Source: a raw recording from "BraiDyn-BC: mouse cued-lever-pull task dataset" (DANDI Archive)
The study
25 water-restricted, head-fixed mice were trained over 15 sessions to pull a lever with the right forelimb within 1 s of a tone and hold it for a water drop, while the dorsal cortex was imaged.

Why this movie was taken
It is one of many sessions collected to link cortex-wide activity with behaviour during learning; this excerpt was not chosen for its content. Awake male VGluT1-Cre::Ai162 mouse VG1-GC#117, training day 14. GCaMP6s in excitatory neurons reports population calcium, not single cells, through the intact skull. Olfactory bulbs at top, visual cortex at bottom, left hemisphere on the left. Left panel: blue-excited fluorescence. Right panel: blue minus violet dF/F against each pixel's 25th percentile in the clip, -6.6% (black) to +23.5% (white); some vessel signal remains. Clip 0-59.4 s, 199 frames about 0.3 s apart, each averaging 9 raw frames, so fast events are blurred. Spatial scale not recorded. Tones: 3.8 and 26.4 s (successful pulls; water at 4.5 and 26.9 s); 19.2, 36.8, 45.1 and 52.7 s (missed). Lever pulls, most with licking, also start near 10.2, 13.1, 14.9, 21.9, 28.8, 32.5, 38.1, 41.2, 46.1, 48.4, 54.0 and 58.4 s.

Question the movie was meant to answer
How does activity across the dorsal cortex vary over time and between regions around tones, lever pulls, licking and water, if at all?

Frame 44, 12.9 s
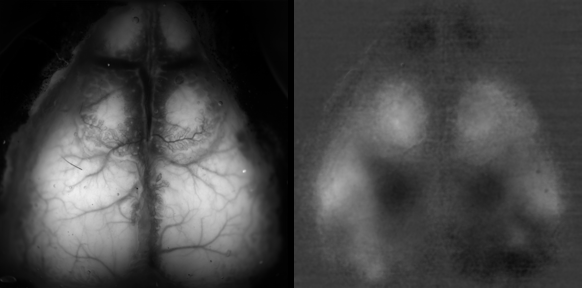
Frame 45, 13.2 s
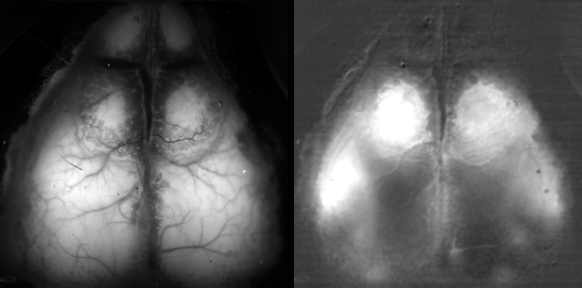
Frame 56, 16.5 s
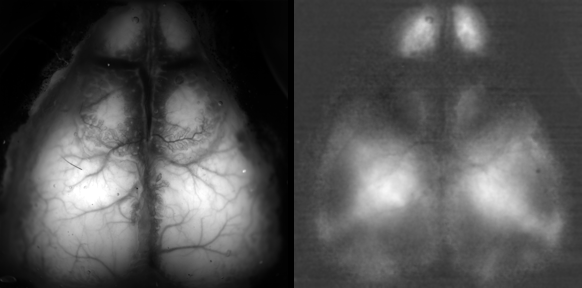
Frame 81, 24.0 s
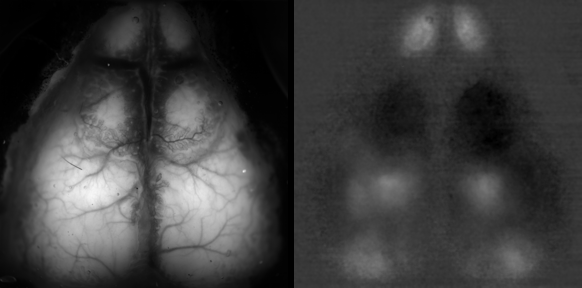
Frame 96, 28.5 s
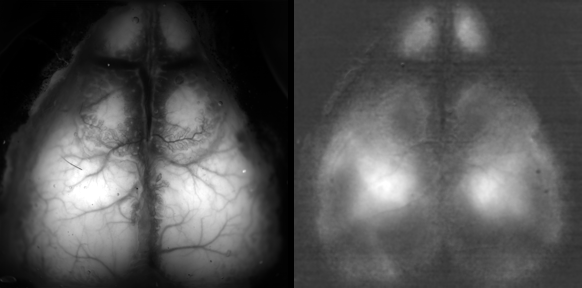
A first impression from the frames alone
Visual cortex flares just before several pulls, and the dominant side changes although the pulling limb does not. Frames: a right visual patch stands out at 9.9 s (pull 10.2 s). The left posterior margin is active at 21.9 s (pull 21.9 s). Both sides are active at 32.1 s (pull 32.5 s). At 40.8 s the left exceeds the right (pull 41.2 s), while frontal and somatosensory cortex are deeply low. The right is broader at 45.6 s (pull 46.1 s), and the notes report patches at 53.7 s (pull 54.0 s). At 40.8 s the flare appears within about one averaged frame, and the frontal surge follows in the next. Knowledge: arousal, eye movement and visual input can all drive mouse visual cortex. Inference: the changing side argues against a fixed right-forelimb command and suits gaze, one-sided visual input or local spontaneous events that accompany the decision to move. Visual cortex stays low before the 58.4 s pull, so the flare is not required.

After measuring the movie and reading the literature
Visual-cortex flashes precede some pulls, not reliably
In this recording the visual cortex brightened, sometimes more on one side, before several lever pulls, but a sudden flash preceded only 2 of 14 pulls, five other recordings show no such rise, and similar flashes and side imbalances also occur many seconds away from any pull.

What could not be tested comes first: no eye, lid or face trace and no separate violet channel were available, so the cause of these events is open. The claim that flares go with pulling was tested in five other movies and was not repeated.

The visual cortex in this recording does brighten before several lever pulls, and the stronger side does change. Left/right signals were 0.5/4.4% at 9.9 s, 9.2/3.4% at 21.6 s, 8.3/11.1% at 32.1 s, 15.0/8.4% at 40.8 s and -0.1/5.1% at 53.7 s; off-brain noise was below 0.2% and uncorrected blue fluorescence agreed. Image shift was negligible. Only 2 of 14 pulls follow a sudden flash, with visual cortex rising 10-14% while frontal cortex waits for the next frame. The rest are ramps or weak patches.

Within this movie, pulls are preceded by more visual rise than moments matched for cortex-wide activity, even without the three largest cases (0.90 against -0.17%, p=0.0005). Across five other movies and 61 pulls there is none (0.81 against 1.09%, p=0.82). Flashes recur: 10 in four movies, 4 of them in the 0.6 s before a pull (p about 0.01), but 2 of 8 without this movie (p=0.13). Two in rec_16130729 came 17.9 and 9.2 s before the next pull in a still animal. A weak or session-specific coupling remains possible.

The changing side is ordinary. Large left-right differences occur in 6 of 6 movies, often seconds from a pull; extra imbalance before pulls depends here on the largest events. V1 is less coupled across hemispheres than motor or limb cortex, though lateral somatosensory cortex is looser still. The nearest paper, PMC6510533, reports weaker coupling in monocular V1. The first reader's inference against a fixed right-limb command is sound for the asymmetry; "accompany the decision to move" goes too far.

Likeliest is spontaneous or eye-related activity. Saccades activate mouse V1 even with the retina silenced, about three per minute when head-fixed (PMC9534749). This is inference. The source paper links VISp to pupil dilation in one session; a self-paced lever study found visual cortex the latest predictor (PMC9671502).

Processing could not create the flashes, which are in the blue signal. But averaging nine raw frames (0.3 s) and pull times rounded to 0.1 s limit the visual-before-frontal order to about one frame, one clip baseline affects levels, fixed ROIs can turn a shifted patch into a side difference, and a one-minute excerpt can by chance gather pre-pull events.

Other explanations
1) Arousal or quiet-to-active transition behind both flash and pull (about 17%). For: global level before both flashes here, two in 721 and one in 929 is at percentile 0.04-0.13. Against: percentile 0.25-0.58 for the four in 729 and 0.46 for the other in 929; matching on global level does not remove the effect here. 
2) A visual precursor accompanying the decision to move (about 8%). For: the rise in this movie. Against: 0 of 5 other movies, two from this mouse; a flash precedes 2 of 14 pulls here and, at the same threshold, 2 of 61 elsewhere; no flare at 58.4 s. 
3) Lever-detection lag: movement before the logged pull. The paper says forepaws and nose move first. Could explain 13.1 s, where M2 rises with V1, and part of the gentle pre-pull rise; not visual-only flashes. 
4) Motion, blood or correction artefact (about 3%). Against: shifts at most 0.02 px and blue-only agreement. One apparent flare in 929 (34.8 s) has a banded edge and was excluded. 
5) Stray light or stimulus (about 2%): no visual cue in the task, excitation light shielded; not directly tested. 
6) Aberrant Ai162 events: authors report none; not tested here.

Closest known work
Nearest: PMC6510533 (opened, passages): widefield voltage and calcium; ongoing activity largely bilateral but less so in monocular V1. Same: loosely coupled left and right V1. Differs: visual wheel task, no forelimb pulls. Left as new: only the description of brief flashes over visual cortex around self-paced pulls. 
PMC9671502 (opened, passages): self-initiated lever pulls with widefield calcium; visual cortex decoded pulls latest, and its variance changed less beforehand. Same: task type. Differs: no single-event side analysis in passages read. 
PMC9534749 (opened, passages): saccades drive direction-selective V1 responses even with retina silenced, about 3 per minute when head-fixed. Candidate cause; single-unit, no pulls. 
PMC10506534 (opened, passages): saccade-responsive cells across mouse visual areas; eye contralateral to the imaged hemisphere, no pulls. 
PMC10466800 (not opened): review of blinks.

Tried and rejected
My first count of 5 of 10 flashes near a pull included one whose frame starts just after its pull (729, 28.8 s); the strict before-only count is 4 of 10. The enrichment depends on threshold: rises above 4%, 5 of 24, p=0.18; above 5%, 5 of 15, p=0.02; above 6%, 5 of 13, p=0.007; above 7%, 4 of 10, p=0.012; without this movie p = 0.49, 0.14, 0.09, 0.13. "Brief, with limb cortex flat or falling" is not general: two 729 events (28.8, 35.4 s) plateau near 18%, and at 35.4 s limb cortex rises 7.4%. Visual mean before pulls is low rather than high in most movies (percentile 0.17 here, under 0.2 in four others). Residual after removing the global signal: percentile 0.90 here, 0.29-0.75 elsewhere. No fixed lag to tones: 729 flashes at 10.8 and 19.5 s come 2.7 and 1.7 s after one. Global events of 900, where M2 rises with V1, not counted. ROIs, windows and criteria were chosen after seeing the data and not corrected for multiple tests: p values are exploratory.

